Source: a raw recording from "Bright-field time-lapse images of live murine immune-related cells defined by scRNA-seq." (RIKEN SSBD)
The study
The depositors filmed single live mouse cells, then isolated each with an automated cell picker and assigned its type by single-cell RNA sequencing. One set covers three cell lines (T cell, leukemia, hematopoietic progenitor), the other primary blood mononuclear cells (CD4+ T, CD8+ T and B cells).

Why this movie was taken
It is one of many single-cell recordings that pair a cell's appearance over time with its sequenced type; it was not chosen for a particular event. This cell was assigned to the hematopoietic progenitor line; the three lines were apparently imaged as a mixture (inferred from the file name). Nikon Ti2-E, 20x objective, greyscale bright field, one focal plane, no label: brightness is optical contrast and depends on focus. 30 frames, 1 min apart, 0 to 29 min; no printed clock or scale bar. The field is a 32 x 32 µm crop, enlarged 4x (0.08 µm per pixel as shown; original 0.32), with fixed contrast and no frame averaging. The crop appears re-centred on the cell, so travel cannot be measured and neighbours or debris may seem to shift. Any other cell in view is of unknown type. No treatment or control is recorded; medium, temperature and substrate are unknown.

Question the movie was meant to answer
What do the shape, outline and internal texture of a live cell of this type look like over half an hour, and do they change?

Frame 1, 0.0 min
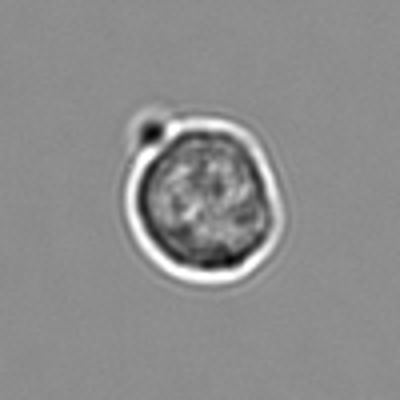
This is a single mouse cell from a hematopoietic progenitor line, a proliferating blood-cell precursor that normally lives in suspension or only weakly attached. In such cells a large nucleus usually fills much of the volume, surrounded by a thin cytoplasm with mitochondria, vesicles and many ribosomes. An actomyosin cortex under the membrane sets the shape: even tension rounds the cell, while local weakening or actin assembly lets it bleb, ruffle or polarise. The recording asks how stable that shape and the internal texture are over half an hour, in a cell whose identity was later read from its RNA.

At the start the cell is intact and mostly rounded, with a body about 10–11 µm across and a sharp, continuous refractile edge, which fits a sealed membrane and a cortex under tension. It is not perfectly round: one flank is flattened and meets the lower side at a blunt corner, so cortical tension or protrusion is probably uneven there. The interior is mottled, as expected from organelles and nuclear structure overlapping in unlabelled optics, and no nuclear boundary can be assigned. A dense body of roughly 2 µm sits against the surface; it could be a small protrusion, a shed vesicle or adhering debris, and whether it stays attached and changes shape will help decide.

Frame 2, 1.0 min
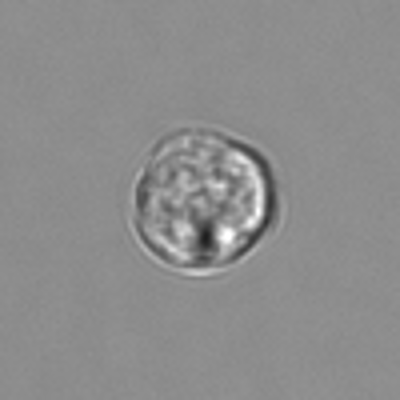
The progenitor stays intact and about 11 µm across, but its surface is not static: the flattened flank has filled out into a convex curve within a minute, while the margin where the dense body sat is now slightly flattened. The cortex may have relaxed or pushed outward locally, or this weakly attached cell may have rolled and turned a different profile toward us. Rolling would also explain why the mottled texture has rearranged throughout.

The dense body is no longer at that margin, so a stable protrusion there is less likely. It could have detached, been withdrawn or been carried above or below the cell. A dark spot beside a bright one now lies inside the outline near the opposite margin; it could be that body or a vesicle or granule, and one interval cannot link them.

The thick refractile edge has faded, but unevenly: along one flank it is now dark outside and lined by a pale band, while the rest is merely faint. That fits a cell that has tilted or changed height, so that its sides lie at different levels, better than a uniform focus change. It does not indicate membrane damage or lost tension.

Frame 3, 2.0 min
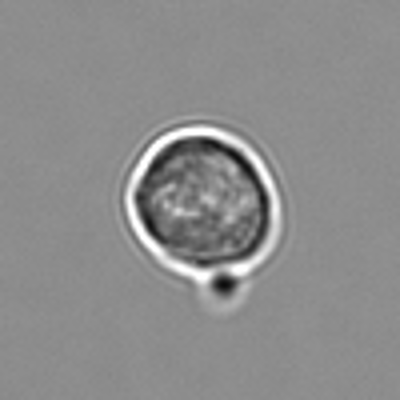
The progenitor again carries a dense body of about 2 µm just outside its lower margin, and the dark spot seen inside the outline a minute ago is gone. The simplest reading is that one body persisted, lay over or under the cell edge at 1 min, and has shifted roughly 4 µm into the clear. That favours an adhering vesicle or particle carried round as the cell rolls, or moving along its surface, over an internal granule. Its compact dark core argues against a simple fluid-filled bleb, but a short dense protrusion remains possible because the cell's edge flares around it and may hide a neck.

The cell keeps its size but has a blunt corner on one flank between straighter edges, so either its cortex is unevenly tensed or rolling shows another profile. The thick refractile edge has returned all round in the same minute that the body swung clear, as expected if the cell had tilted or risen and then settled back; a focus shift could contribute. The finer, weaker interior texture therefore cannot be assigned to organelle movement.

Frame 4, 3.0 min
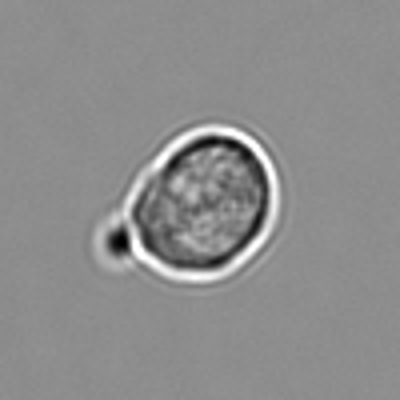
The progenitor has turned in the plane by about 80°, carrying the dense body with it. The body has moved about a fifth of a turn around the margin, roughly 9 µm in a minute, while staying against the cell. The long axis of the outline and the coarse pattern of the interior have turned by nearly the same angle, so most of the texture change here is rotation, not organelle transport. This strengthens the case that the body is attached, or at least held, rather than drifting past a still cell.

Some reshaping came with the turn. The cell is more elongated and now tapers toward the body through a low, broad bulge, roughly 4 µm along the margin, with a shallow shoulder where it meets the rounder main part; only a slight flare lay beside the body a minute ago. The cortex there has probably weakened and yielded to internal pressure, as in a broad bleb, or actin assembly has pushed it out. A bulge tilting into profile remains possible. Shading from the nearby edge prevents deciding whether the bulge holds fewer organelles than the main body.

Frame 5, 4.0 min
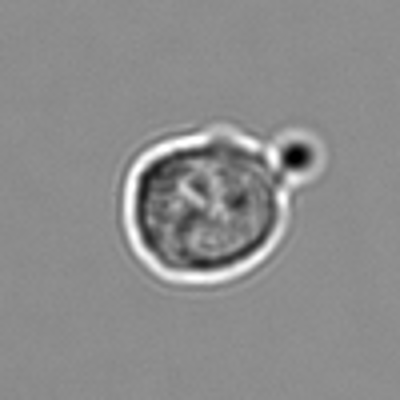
The progenitor has probably rolled again: the dense body now sits almost diametrically opposite its last position, about half a turn in a minute, yet still beside the cell. A turn in the plane, an end-over-end tumble or the body sliding over the surface would all fit, and a second particle cannot be excluded. The body stands slightly clear of the margin, where the cell's refractile edge is broken by a small dark spot. That could be a thin tether or neck, which revives the protrusion idea, or just their overlapping optical fringes.

The broad bulge is no longer recognisable, and a new narrow bump, roughly 2 µm wide, rises from another stretch of margin near the body. It could be a small bleb or ruffle where the cortex has yielded locally, or the earlier bulge seen from another angle. The interior shows coarser dark patches and a bright bar, probably organelles or nuclear structure brought into view by rotation or focus. Elsewhere the edge remains sharp and continuous, so the cell appears intact.

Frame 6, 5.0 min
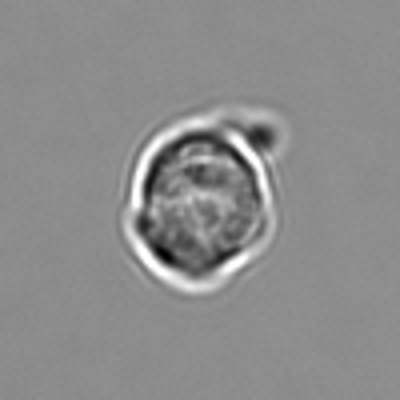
The progenitor is probably reshaping its cortex now, not just rolling. The dense body has shifted only about 20° around the margin, yet the rounded outline has become angular and longer on a new axis. A simple in-plane turn cannot produce that, though tilting could contribute.

Two low bulges flank the cell on opposite sides, and the far end narrows to a blunt tip. One bulge is a pale cap with a fine arc along its base. That would fit a small bleb, with membrane lifted off the cortex and the arc marking the old boundary, but actin-driven ruffles or overlapping edges could look the same.

A faint curved rim runs from the margin, near the earlier narrow bump, out to the dense body. If it is real membrane, the bump may have spread into a thin flap around or beneath the body, strengthening the case for a cell-connected protrusion. The body is fainter and more blurred, probably from a change in height, so merging fringes could also make this rim.

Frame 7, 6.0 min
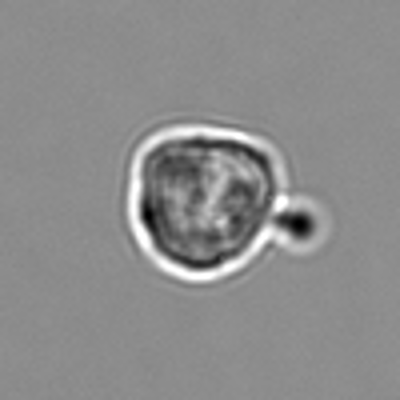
The progenitor has probably turned about 60° in the plane while its outline rounded up. The dense body has swept that far around the margin. The bulge on the opposite flank may correspond to the new upper corner, and a dark patch under the edge has shifted the same way, though by less. The match is imperfect: the cell is now more compact, a rounded triangle without the blunt tip, so cortical tension has probably pulled in some of the bulges, unless tilt hides them.

The body is sharp again and joins the cell through a dark neck about 1.5 µm long, where the refractile edge is interrupted. This strengthens the case for a physical link, either a stalked protrusion or a vesicle or particle held by a membrane tether; overlapping fringes could still mimic continuity. The broad rim seen around it a minute ago is gone, so that was either a short-lived flap or merged fringes while the body lay out of focus.

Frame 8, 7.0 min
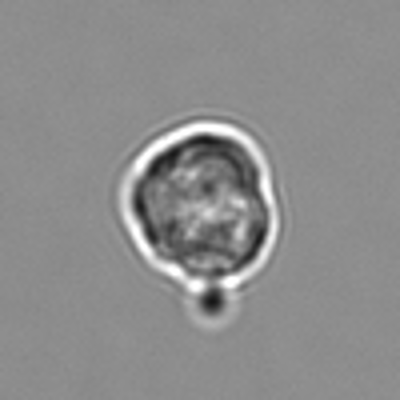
The progenitor has mostly turned in the plane over this minute, about 70°. The dense body, the blunt corners of the outline and the dark patch under the edge have all swept round by similar amounts, a closer match than in earlier intervals. That argues for the body being carried with the cell rather than sliding over it. Its persistent join to one margin strengthens the case for a physical link, though not whether it is a protrusion or an attached vesicle or particle.

Some reshaping accompanies the turn: the margin tapers toward the body, the dark neck is shorter, and a formerly flat side now has a shallow dent. Cytoplasm may have moved into the neck base, or the link may have shortened; tilt could mimic both. A pale cap bounded by a dark arc lies just inside this margin, possibly organelle-poor cytoplasm. At the opposite end, another arc bounds a smoother area with a dark spot, possibly a nuclear edge and nucleolus, but unlabelled optics cannot confirm this.

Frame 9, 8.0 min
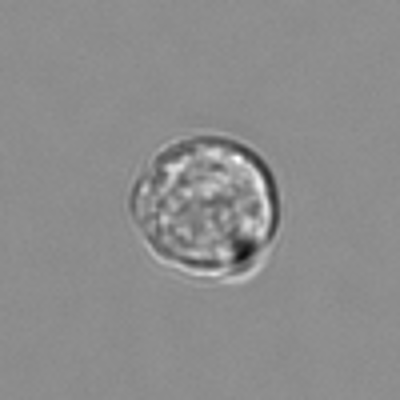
The progenitor has probably tilted or changed height again while rounding up over most of its surface. Its edge has faded unevenly: one half is dark outside and lined by a pale band, the other faint, as if the two sides lie at different levels. The dense body has shifted about 30° around the cell and roughly 3 µm inward, and now lies inside the outline beside a low pale cap. Tilting that carries it over or under the edge is the simplest reading, and repeats what was seen at 1 min; withdrawal of a protrusion is the alternative.

On the flank where the edge is faint, a shallow cap about 5 µm long and 1–1.5 µm high now stands out, with a thin outer edge and a notch at one end. Much of it is smooth, though a bright granule or two lie near one end. This fits a broad bleb, where membrane has lifted from the cortex and cytoplasm has entered, but a bulge tilted into profile is also possible, since no clear counterpart was visible a minute ago. The dent has gone, so cortical tension has probably evened out there unless tilt hides it. The finer granularity mainly reflects the changed height, so it does not show organelle rearrangement.

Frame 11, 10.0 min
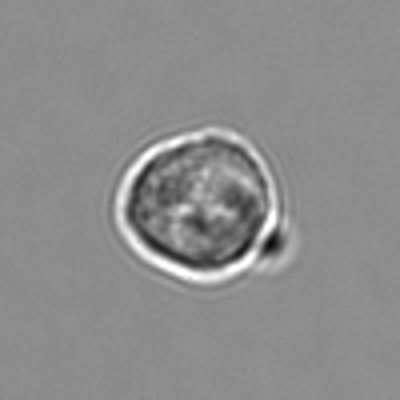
The progenitor has probably kept turning, by roughly 150° in the first minute and 125° in the second: the dense body passed to the opposite margin at 9 min, then came back close to its 8 min side. In the second minute the outline turned by nearly the same angle, which favours the cell carrying the body. It now stands clear of the outline, so its disappearance inside the edge was probably overlap during a tilt, not withdrawal.

A continuous refractile rim now separates the body from the cell, with no dark neck. This weakens the case for a broad-based protrusion and favours an adhering vesicle or particle, though the brighter, thicker rim could hide a thin tether. The pale crescent has moved with the body, so the low cap beside it at 8 min was probably part of it or its optical fringe.

The flank cap was already gone by 9 min. Blebs in other cells expand within 10–30 s and retract over 1–2 min (PMC4632591), so a bleb pulled in by the recovering cortex is plausible, but rotation could also have hidden it. A blunt corner persists, so the cell remains unevenly rounded, with no visible rupture.

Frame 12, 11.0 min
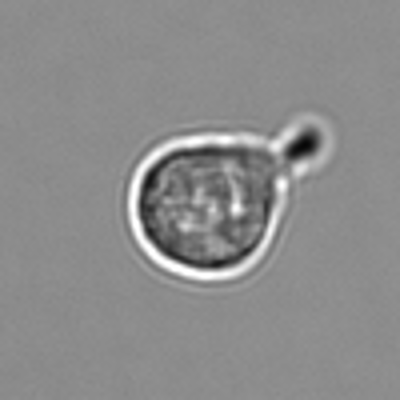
The progenitor now looks polarised, with a rounded main body tapering into a dense, finger-like projection. The dense core is about 3 µm long and points straight outward, its tip roughly 3–4 µm farther from the cell centre than a minute ago. Two fairly straight flanks converge on its base, where the refractile edge opens over about 2 µm and one side runs on along the projection. This looks like continuous membrane, so the 10 min preference for an adhering vesicle or particle now looks too strong: a stalked protrusion is more likely, though a tightly attached elongated particle is not excluded.

Actin assembly or cortical contraction pushing cytoplasm into the stalk could have lengthened it; an already long projection swinging into the focal plane would look the same. The projection also lies about 60° around the margin, so rotation probably continued. The earlier blunt corner has smoothed out, suggesting even tension away from the projection, unless turning hides the corner.

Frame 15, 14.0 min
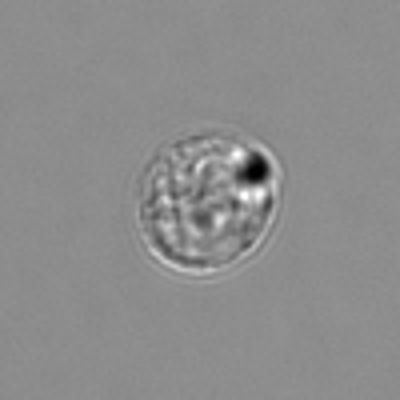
The progenitor keeps tumbling while its cortex gives way and recovers locally. The dense projection swings about 110° around the cell by 12 min, with the outline turning by the same amount, then back by about 145° at 13 min, and at 14 min overlies the cell just inside its edge. It now looks compact and round, about 2 µm across, as expected if the 3 µm finger were seen nearly end-on; retraction or rounding of the finger could look similar.

At 12 min the cell tapered into a short neck, where the refractile edge opened and dark material ran outward without a break. That again favours a cell-connected protrusion, although at 13 min the edge passed unbroken beneath it, so a tightly held particle is still possible.

A pale, smooth cap, about 5 µm long and 1 µm high, appeared on one flank at 13 min and is unrecognisable at 14 min. This fits a short-lived bleb pulled back by cortical actomyosin, as proposed at 8 min, though rolling or refocusing could hide it. The outline is now nearly round and intact; the thinner rim and coarser texture mostly reflect a change of focus or height.

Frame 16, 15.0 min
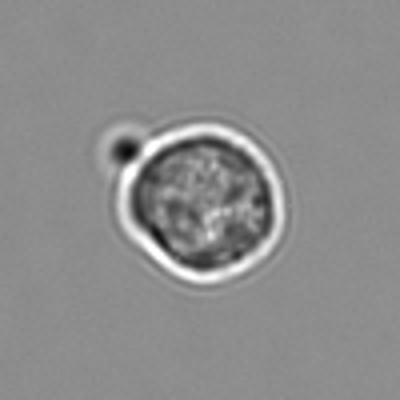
The progenitor has tumbled again and lost its nearly round profile. The dense body, which overlay the cell edge at 14 min, now sits just outside the margin, about 110° around the cell, so its time inside the outline was overlap rather than uptake.

It stays compact, about 2 µm across, even when seen beside the cell. The 11 min finger viewed end-on is therefore no longer a sufficient explanation for the round shape: the projection has probably shortened or rounded up, unless it still tilts out of focus. The cell's refractile rim thins and dips where they meet but is not clearly open, which fits a narrow neck or a tightly held vesicle or particle.

About a quarter turn away, a roughly 5 µm flank is flattened to slightly concave, with a dark band beneath it. Local cortical contraction could draw it in, or low bulges on either side could leave it recessed; rotation may simply have exposed it. The thick rim and softer texture mainly reflect refocusing.

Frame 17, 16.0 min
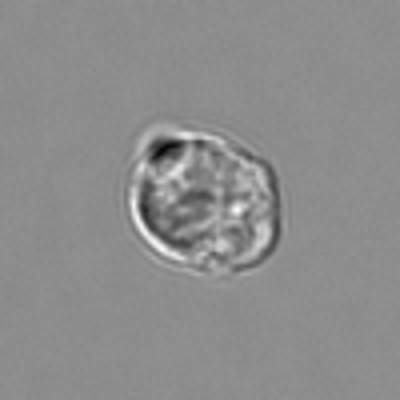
The progenitor has probably tilted, so that its two sides now lie at different heights. One half keeps a bright edge, while the opposite half has a dark outer edge lined by a pale band; a uniform focus change would not reverse only half the margin. That half is set off by a shoulder at one end and a ragged notch at the other, so it could also be a broad, thin bulge or ruffle where the cortex has yielded. It contains granules over part of its length, which argues against a purely fluid-filled bleb.

The dense body has shifted only about 20° around the cell but roughly 2 µm inward, and now appears as a dark crescent under a slightly raised edge. Overlap during tilt fits the earlier episodes; withdrawal into a broader bump is the alternative. The recessed flank is convex again, so any local contraction there was brief, unless tilt hides it. The notch does not establish rupture: no material is visibly escaping.

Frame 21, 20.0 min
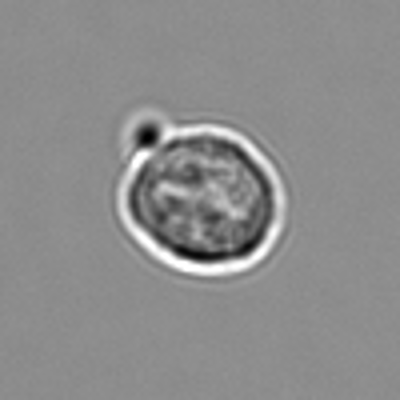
The progenitor keeps rocking and reshaping its cortex, then settles into a smooth oval about 11–12 µm long. The dense body swings roughly 90° around the margin by 18 min, then returns by 20 min close to where it began. A pivoting, weakly attached cell would do this, though the body could also move along the surface.

The body stands outside at 17 min, lies inside a blunt corner at 19 min, and is clear again at 20 min, which again favours overlap during tilt over lasting withdrawal or uptake. The outline tapers around it at 19 min, and the refractile edge opens beside it at 18 and 20 min, so a membrane stalk remains likely but unproven.

At 18 min one flank is concave beside a low, granular bulge, and both are gone by 20 min. Cortical actomyosin has probably evened out the tension, unless rotation hides them. The ragged notch disappears by 17 min and the margin stays sharp, arguing against rupture. The thick rim and blurred texture at 20 min partly reflect refocusing.

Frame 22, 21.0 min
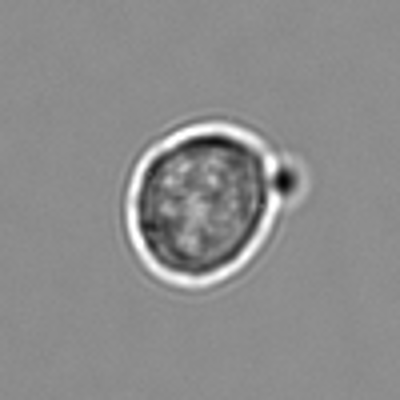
The progenitor has probably pivoted again, mostly in the plane. The dense body has moved about 115° around the cell while staying roughly the same distance from its centre, and the oval outline has turned by a similar amount, about 100°. This favours the cell carrying the body over the body sliding along a still surface. Some tilt or reshaping must accompany the turn, because the dark band under the edge now lies on the opposite side of the cell and has not kept its place relative to the body.

The refractile edge stays open where they meet, now as a gap about 1 µm wide with a faint grey bridge. A narrow membrane neck or tether would fit, though overlapping fringes remain possible.

Cortical tension is probably fairly even: the cell is still about 11 µm long, with one shallow indentation and no clear bleb. Its bright bar has given way to smaller patches under a similar rim, suggesting that turning, more than refocusing, changed the texture.

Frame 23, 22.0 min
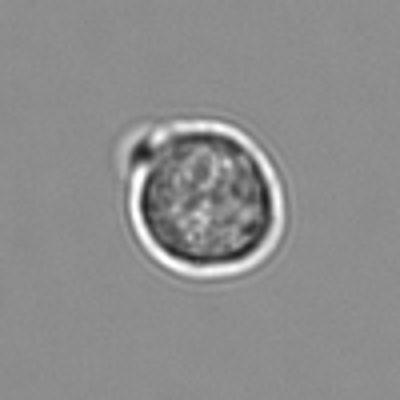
The progenitor has probably tumbled rather than simply pivoted. The dense body has swept about 130° around the margin, but the outline is rounder and matches its earlier shape best after a turn of only about 75–90°. A dark spot under the opposite edge appears to have moved by about 125°, staying roughly diametrically across from the body. If this is the same spot, it supports the cell carrying the body, and the outline then differs because of tilt or reshaping; otherwise the body may have slipped over the surface. The dark band under the edge has not followed, so it is probably optical shading.

The body now sits closer in, filling a roughly 2 µm opening in the refractile edge where grey cytoplasm meets it directly, with a faint outer rim curving around it. This fits a short, broad-based protrusion, perhaps partly drawn in, but tilt could overlap a separate particle with the edge.

The shallow indentation has gone, suggesting more even cortical tension unless rotation hides it. A pale oval loop, about 2–3 µm long, now shows inside; it could be a vacuole, nuclear structure or overlapping granules.

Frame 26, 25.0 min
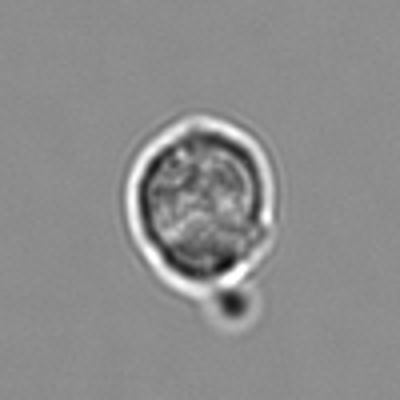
The progenitor probably tumbles, then its dense body stops moving round while its surface goes on changing. The body sweeps about 105–110° in each of the first two minutes, in the same direction if it took the shorter way round, then shifts only a few degrees in the third. The outline does not turn by matching angles in the first two minutes and the interior pattern cannot be followed, so a flat pivot is not enough; tilt, reshaping or travel of the body over the surface must contribute.

During the pause a blunt corner vanishes, the opposite end becomes pointed and a granular bump about 3 µm long appears on the flank near the body. Simple in-plane rotation cannot explain this, so the cortex is probably yielding and recovering locally, although the cell could also have rolled about the axis through the body. Granules reaching the bump's thin edge suggest displaced cytoplasm more than a fluid-filled bleb.

At 24 min the cell tapers into the body through an open edge. By 25 min the body lies about 2 µm farther out than at 22 min, and a bright rim largely separates them. The partial withdrawal suggested at 22 min therefore did not last, or was overlap. A neck may have thinned to a tether, but tilt could hide it, and an adhering particle remains possible.

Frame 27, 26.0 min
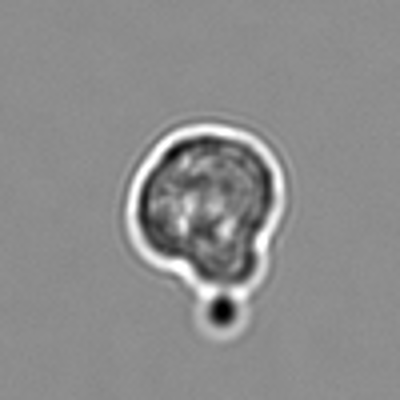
The progenitor is probably reshaping more than turning in the plane. The dense body has again moved only a little, about 10° around the cell, yet the end facing it has become a rounded lobe about 5 µm wide, set off by indentations on both sides. The lobe tip lies no farther from the body. The flanks have drawn in by roughly 1–1.5 µm at the lobe's base, while the opposite, pointed end has become broad and round and the main body slightly wider. This favours cortical actomyosin tightening around the lobe's base and displacing cytoplasm into the main body, over a bleb simply pushing outward.

The interior pattern of a minute ago cannot be recognised, however, so the cell may also have rolled about the axis through the body, which would leave the body in place and show the bump as part of a lobe. Granules fill the lobe, so it holds ordinary cytoplasm. It resembles the rear uropod of polarised leukocytes, a shape that cultured human CD34+ progenitors can also adopt (PMC2794375), but without measured travel that remains a guess.

The bump seen at 25 min has probably merged into the lobe. The body sits at the lobe's tip, across a grey gap under 1 µm wide in the bright rim. That position fits a thin stalk or tether, though an adhering particle remains possible.

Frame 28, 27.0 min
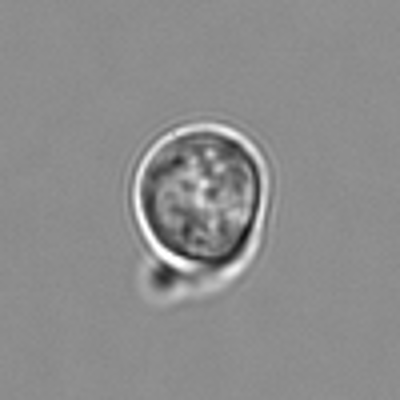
The progenitor has probably tipped its lobe out of the focal plane rather than reabsorbed it. The sharply focused body is now a smooth oval, about 1 µm narrower than before, and the indentations at the lobe's base are gone. If cortical tension had simply pushed the lobe's cytoplasm back, the main body should have filled out. Instead, a faint, blurred cap skirts the lower margin for several micrometres, running from one flank to the dense body. It is probably the lobe seen at another height, perhaps flattened; partial retraction or a thin ruffle could contribute.

The dense body has blurred too, moved about 30° around the cell and come roughly 2 µm closer in projection. A dark streak links it to the cap's base, which again fits a membrane connection. A similar rim appeared at 5 min, also when the body was blurred, so merged fringes remain possible. The finer interior texture and thinner rim may reflect tilt or focus, and the cell shows no sign of rupture.

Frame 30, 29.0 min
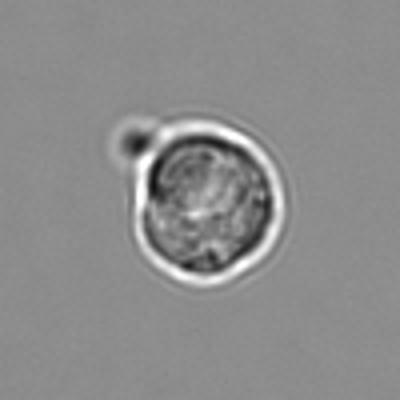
The progenitor kept its lobe through the 27 min tilt: a granule-filled lobe about 5 µm wide is back in focus at 28 min, supporting tipping out of the focal plane over reabsorption. By 29 min the cell is rounder, with only a low, broad bulge between two shallow indentations. Cortical tension has probably begun spreading the lobe's cytoplasm back into the body, unless the lobe has tilted again.

The dense body sits at the lobe's corner at 28 min, then sweeps about 75° further around the margin, while the bulge stays near the lobe's former position. If they are the same structure, the body moved relative to it, which weakens the 26 min idea of a stalk fixed at a uropod-like tip. A particle sliding on the membrane, or rolling with reshaping, would fit. The edge, unbroken beside it at 28 min, opens again at 29 min, so a tether remains possible.

Over the half hour, the cell stays intact and similar in size, but its outline is repeatedly remodelled; much of its changing texture reflects turning and focus.

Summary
This hematopoietic progenitor behaves as a weakly attached, roughly 11 µm cell. Its actomyosin cortex probably keeps it near-round while yielding and recovering locally. It stayed intact for 29 min, with no visible leakage or division.

Two processes ran together. The cell turned and tilted, with a dense body of about 2 µm staying beside it and often changing position by 60–150° in a minute. In-plane turning is clearest at 2–3 and 6–7 min, when body, outline and interior pattern all turned by about 80° and 70°; outline and body also turned together at 11–12 and 20–21 min. At 21–24 min the body swept about 105–130° per minute but the outline did not follow, so tilt, reshaping or slipping must contribute. At 1, 8, 14 and 16 min the thick edge faded as the body moved inside the outline, which fits tilting or a change of height.

The cell also changed shape: angular at 5 min, tapered into a finger-like projection at 11 min, with a short-lived pale cap at 13 min and a smooth oval by 20–21 min. At 25–26 min the body hardly moved, yet a granule-filled lobe formed; it was in focus at 28 min and low by 29 min. Cortical contraction would explain this, but no cytoskeletal marker was imaged and a roll about the axis through the body is not excluded.

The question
The movie answers this partly. Size and integrity are stable: the cell is about 11 µm across, with a continuous or only locally opened edge at 0, 11, 21 and 29 min. The outline is not stable, ranging from rounded (0 min) to angular (5 min), tapered (11 min), oval (21 min) and gently indented (29 min).

The interior is consistently mottled and granular. Its pattern changes, partly because the cell turns; tilt and focus prevent assigning the rest to organelle movement. The nucleus cannot be outlined confidently. One cell cannot show what is typical, but two other recorded cells of this line are of similar size and also form bulges and granule-filled lobes, without a dense body, so remodelling does not depend on it.

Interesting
1. The dense body stays with the cell from 0 to 29 min, sometimes through an apparent neck (6, 11 min). It could be a stalked protrusion, a tethered vesicle or debris. Another cell of this line carries a larger persistent knob. A midbody remnant is less likely on size: those shed by colon cancer cells measure about 0.2–0.6 µm (PMC7994562), though blur enlarges this body. Persistent association is fairly certain; identity is not. Membrane dye, z-stacks and tubulin or MKLP1 labelling would test this.

2. The cell turns by large angles within a minute, while the knob on the other cell stays near one side. Loose adhesion, cortical activity or fluid flow could cause this. Confidence in turning is high at 2–3 and 6–7 min and moderate elsewhere; one-minute sampling leaves direction ambiguous. Faster uncropped imaging, with fixed cells and beads as controls, would separate passive from active motion.

3. The granule-filled lobe with a constricted base (26, 28 min) could be transient polarisation resembling a uropod, which cultured CD34+ progenitors can form (PMC2794375), or a large bleb containing organelles. The lobe is fairly certain; its mechanism is a guess. Actin, myosin and ERM reporters, with and without myosin inhibition, plus measured travel, would test it.

